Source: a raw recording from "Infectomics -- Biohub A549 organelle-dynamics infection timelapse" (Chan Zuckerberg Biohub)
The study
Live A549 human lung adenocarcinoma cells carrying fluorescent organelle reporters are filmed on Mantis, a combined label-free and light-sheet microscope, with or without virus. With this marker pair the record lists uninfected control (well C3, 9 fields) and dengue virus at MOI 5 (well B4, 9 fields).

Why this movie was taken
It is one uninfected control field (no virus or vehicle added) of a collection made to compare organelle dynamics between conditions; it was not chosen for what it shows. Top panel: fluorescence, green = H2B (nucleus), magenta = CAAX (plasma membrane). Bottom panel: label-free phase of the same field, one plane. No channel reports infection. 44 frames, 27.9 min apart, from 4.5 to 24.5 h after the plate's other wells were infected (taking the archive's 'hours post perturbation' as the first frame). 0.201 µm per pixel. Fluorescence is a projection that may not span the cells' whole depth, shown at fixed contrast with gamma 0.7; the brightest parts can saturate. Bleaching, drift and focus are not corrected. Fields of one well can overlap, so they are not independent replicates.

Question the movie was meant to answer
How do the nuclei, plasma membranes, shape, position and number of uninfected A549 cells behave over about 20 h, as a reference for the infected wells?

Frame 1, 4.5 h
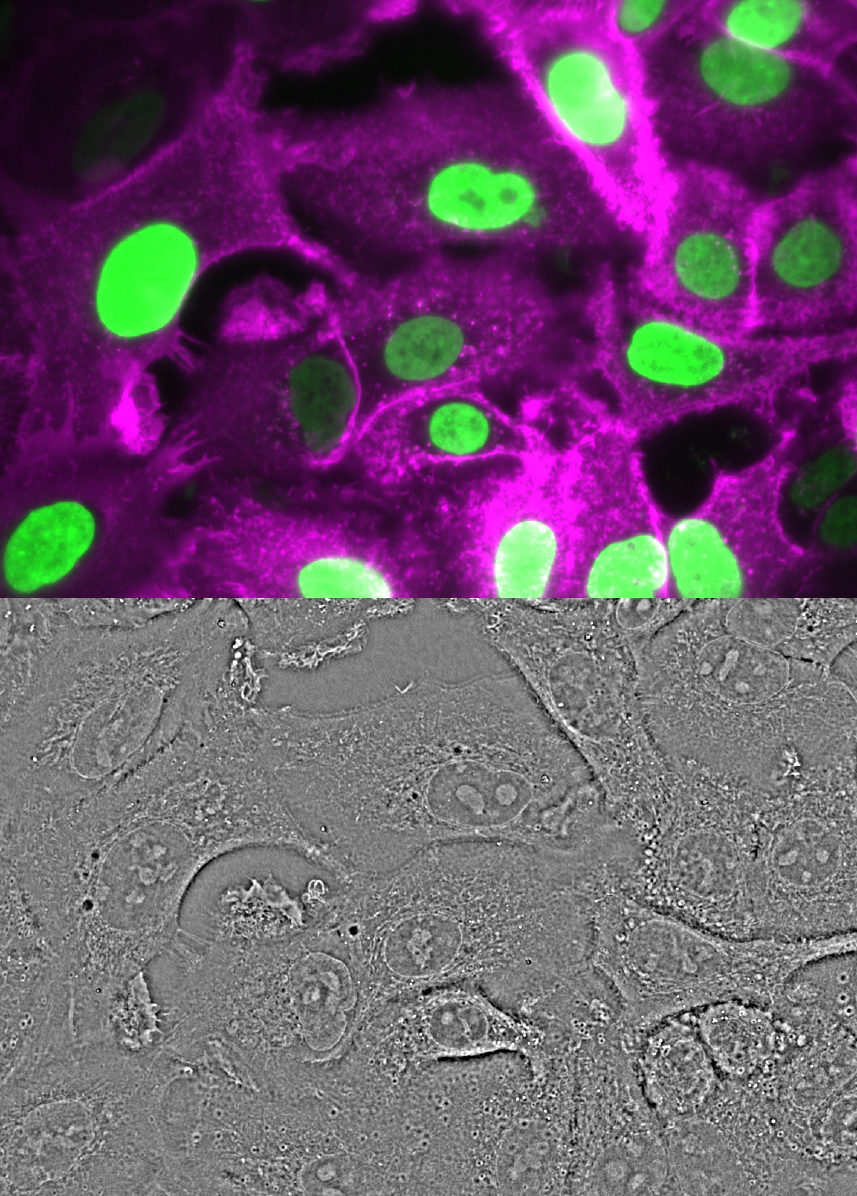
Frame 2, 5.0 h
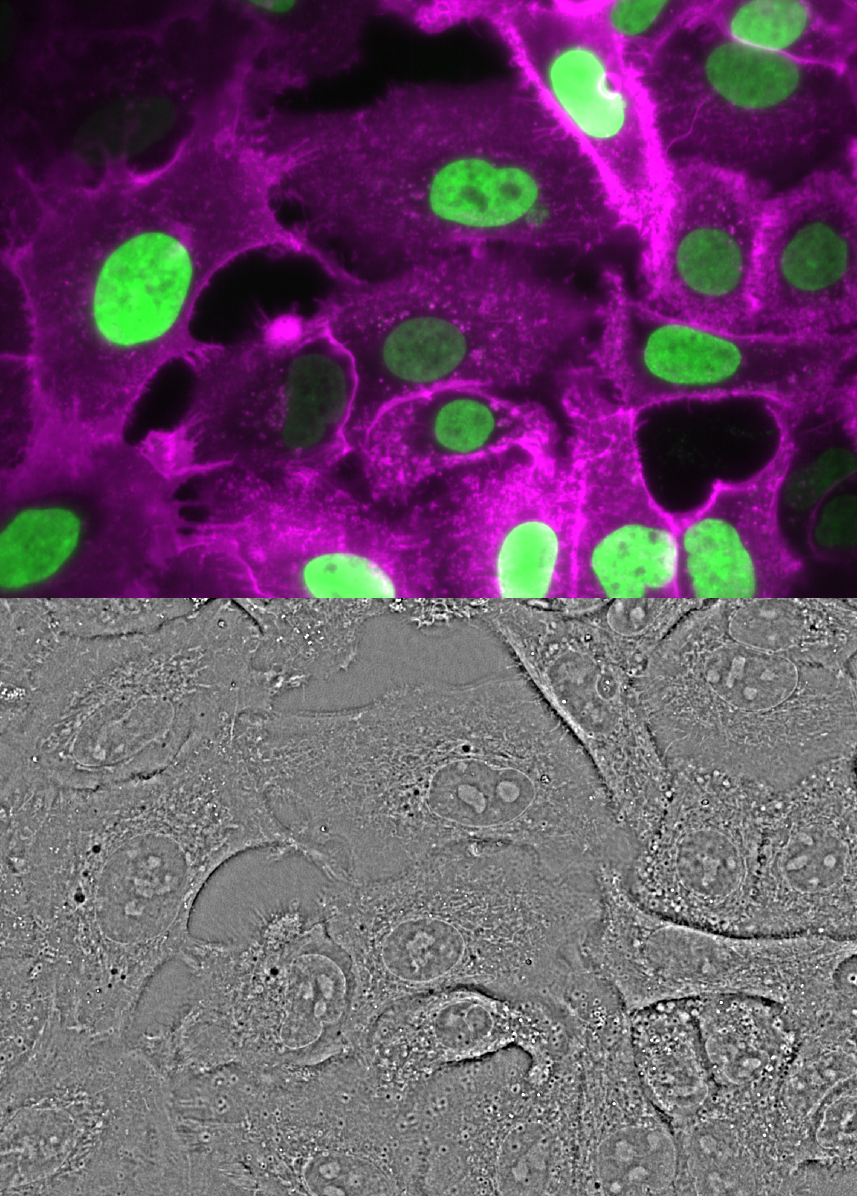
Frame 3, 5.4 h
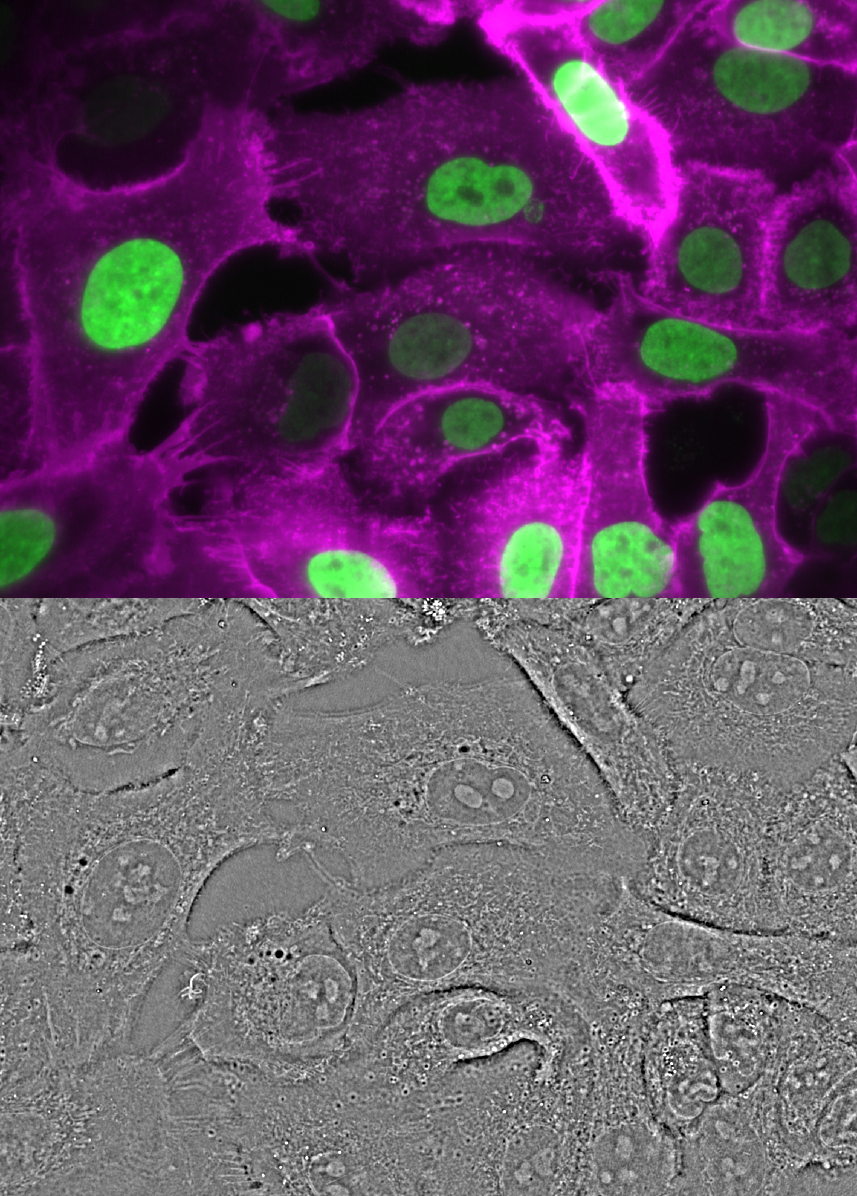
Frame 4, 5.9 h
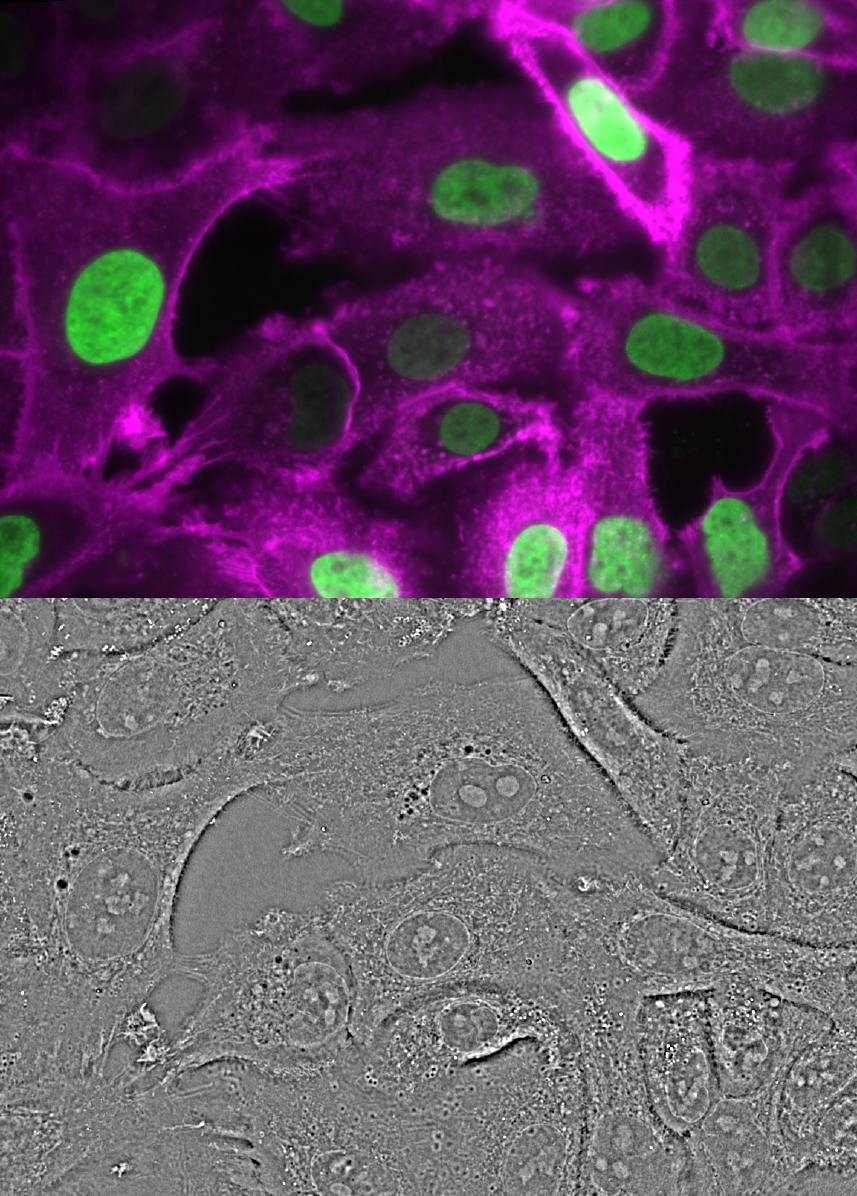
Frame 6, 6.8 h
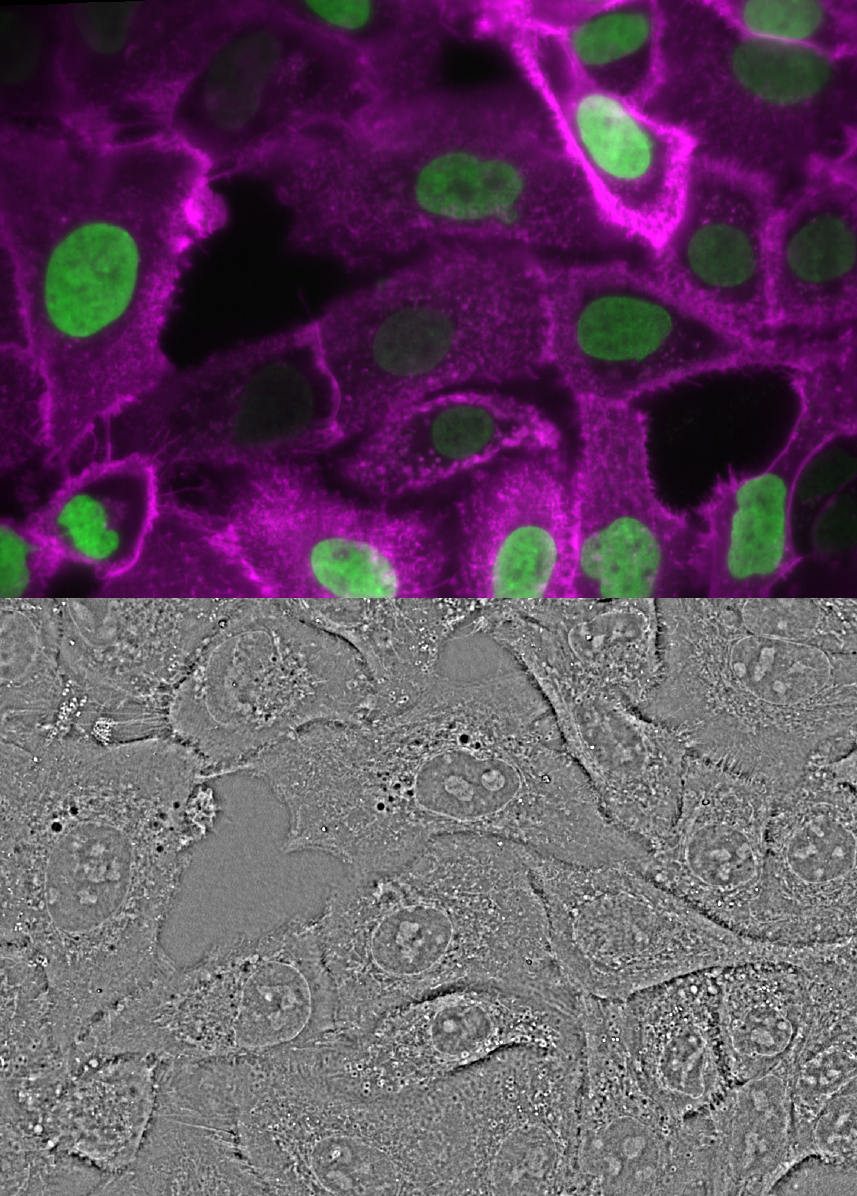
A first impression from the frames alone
A micronucleus travels halfway round its nucleus, then docks and becomes denser. In the frames the body lies at the lower right of the bilobed nucleus from 4.5 to 8.7 h. It is beneath the nucleus at 9.2-9.6 h and on its left from 10.1-10.5 h. It stays there, clearly separate at 13-16 h, then closes on the nuclear margin from about 17 h. The paired nucleoli keep roughly the same left-right arrangement, so simple rotation of the nucleus does not obviously explain the move. At 5.4 and 7.8-8.2 h the body looks hollow or ring-like; later it is small and solid and ends brighter than its nucleus. Inference: motors or cytoplasmic flow moved a micronucleus independently, and its chromatin then compacted, perhaps after its envelope changed. Micronuclear envelope rupture and compaction are known in other cells, but movement, docking and compaction in sequence in one uninfected interphase cell is worth following.

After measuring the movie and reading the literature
A micronucleus half-circles a nearly still nucleus
In one uninfected lung cancer cell, a small H2B-labelled body that is probably a micronucleus moved halfway round the main nucleus in about 18 hours while that nucleus turned by only about 13 to 25 degrees; what moved it is not known.

The tests that would settle cause and identity could not be run: there is no DNA, lamin, import or cytoskeletal marker, no z-stack and no perturbation. No comparable body was recognised in six sampled frames of each of five other movies (0 of 5). Everything below concerns one body in one cell.

A flat uninfected A549 cell carries, beside a bilobed nucleus, a 3.8 µm round H2B-positive body without a matching CAAX object. At frame 3, phase shows a small bounded compartment there. A micronucleus is the likeliest identity.

The movement is real. Around the nuclear centroid the body goes clockwise by 180° from frame 1 to frame 40, with 103° of it in 2.3 h. The axis through the nucleoli turned about 13-25°. Projection along the optical axis cannot create this in-plane path, and relative coordinates remove stage drift.

The docking needs correcting. The body lay at the nuclear margin in frames 1-11, separated by up to 4.4 µm in frames 12-28, and returned from 17.5 h. Contact is a projected contact.

What moved it is untested. Two readable series of droplet-like bodies drift the same way and a third the opposite way; almost none were detected on the side the body crossed. I lean towards carriage by rearranging cytoplasm, about 45%, with motors at 35%.

Compaction is not supported. Body signal was 0.050, 0.055 and 0.040 at frames 12, 28 and 44 while its nucleus fell from 0.062 to 0.017. The late outline is clipped by the nucleus, and a growing droplet-like body lies against it. Overlap in projection could produce the shrinkage.

One brightness change remains open. From frame 3 to 10 the body lost 1.04-fold, its nucleus 4.3-fold and eight other tracked nuclei 2.7- to 7.9-fold. After frame 10 the body is not exceptional: 2.8-fold, against 2.9-fold in the slowest-fading other nucleus. The body was blurred in frames 4-7, and the projection may not span the cell, so depth or exposure could have produced the whole change. The measures for frames 1-3 also disagree: the core ratio is flat, the mask mean rises. Histone uptake is possible, not shown.

The nearest paper opened, PMC7502055, follows micronuclei in H2B-GFP cells and finds that most persist; its passages do not describe such a path. What is left as new is a single measured half-turn. It is a modest observation, worth counting in raw volumes with an envelope and a microtubule marker.

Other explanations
1. Independent motor-driven transport: about 35%. For: 103° in 2.3 h; opposite-moving series. Against: some co-directional drift. Not excluded.
2. Other or mixed causes (cell-shape change, nucleus sliding past a body held in place): about 15%. The nucleus did shift, but the body also moved in the image, about 33 µm left in frames 1-13. Rotation of the nucleus as sole cause: under 5%.
3. Replacement by another body: under 5%. Present in every frame with similar size.
4. Late chromatin compaction: about 20%. For: area falls, 95th percentile/nucleus reaches 3. Against: body signal flat or falling, clipped mask, integrated ratio halves by frame 44.
5. Early ratio rise due to focus, depth or lower exposure: about 55%. For: blurred at frames 4-7; core signal 0.082 to 0.050 between frames 11 and 12 against 0.078 to 0.062 in the nucleus; the record says the projection may miss depth. Against: sharp at frame 3 (ratio 0.29) and at 8-10 (0.9-1.2).
6. H2B gain by the body: about 30%. For: frames 3-10 fading outside all 9 nuclei. Against: no import marker; after frame 10 the fading is not exceptional; equal early fading holds for the core disc (0.30, 0.31, 0.29), not for the mask mean (0.20, 0.24, 0.29), and frame 1 is 61% saturated in the nucleus.
7. Autofluorescent lysosome or engulfed debris: about 15%. Against: bounded compartment in phase at frame 3, no consistent CAAX-channel signal. For: it fades less than chromatin in frames 3-10.

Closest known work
Nearest opened: PMC7502055 (passages read): up to 96 h HeLa-H2B-GFP imaging of micronucleus fates; most persist, a minority reincorporate at mitosis. Same: a persistent H2B micronucleus followed live. Differs: no path round the nucleus in the passages read. What is left as new is one measured half-turn relative to nucleoli.
PMC2851613 (passages read): HeLa H2B-GFP; abstract says micronuclei are stable for up to one cell cycle. No orbit in the passages seen.
PMC7415759 (passages read): H2B-eGFP koi carp cells; micronuclei appear and reintegrate in interphase. Here no fusion is shown.
PMC8080619 (review, passages read): defective envelope and import, rupture. Here no envelope or import marker.
PMC10837050 (passages read): ruptured micronuclei and cGAS; no matching movement found.
PMC10120019 (not opened; abstract): lipid droplets deform nuclei and condense chromatin in hepatocytes; a lead only.

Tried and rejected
First segmentations failed (lost the body in the nuclear halo in frames 6-8; a check: error) and were replaced by halo-subtracted segmentation seeded on the nucleoli. In a check the nuclear mask takes in part of a neighbour in frames 41-44, so nuclear area, integrated ratios and centroid angles there are unreliable; angles are quoted to frame 40. Nuclear tracks in a check are automatic and not individually checked. Droplet series were read from a plot, not linked. The earlier wording that every nucleus faded more is now limited to frames 3-10. The stated nuclear shift was corrected from 13 to about 15 µm, and the claim of a first docking at 17 h was withdrawn. Nuclear rotation as sole cause was rejected. Searches for micronucleus motility and perinuclear circulation returned no matching paper; they cover titles and abstracts of open papers only.

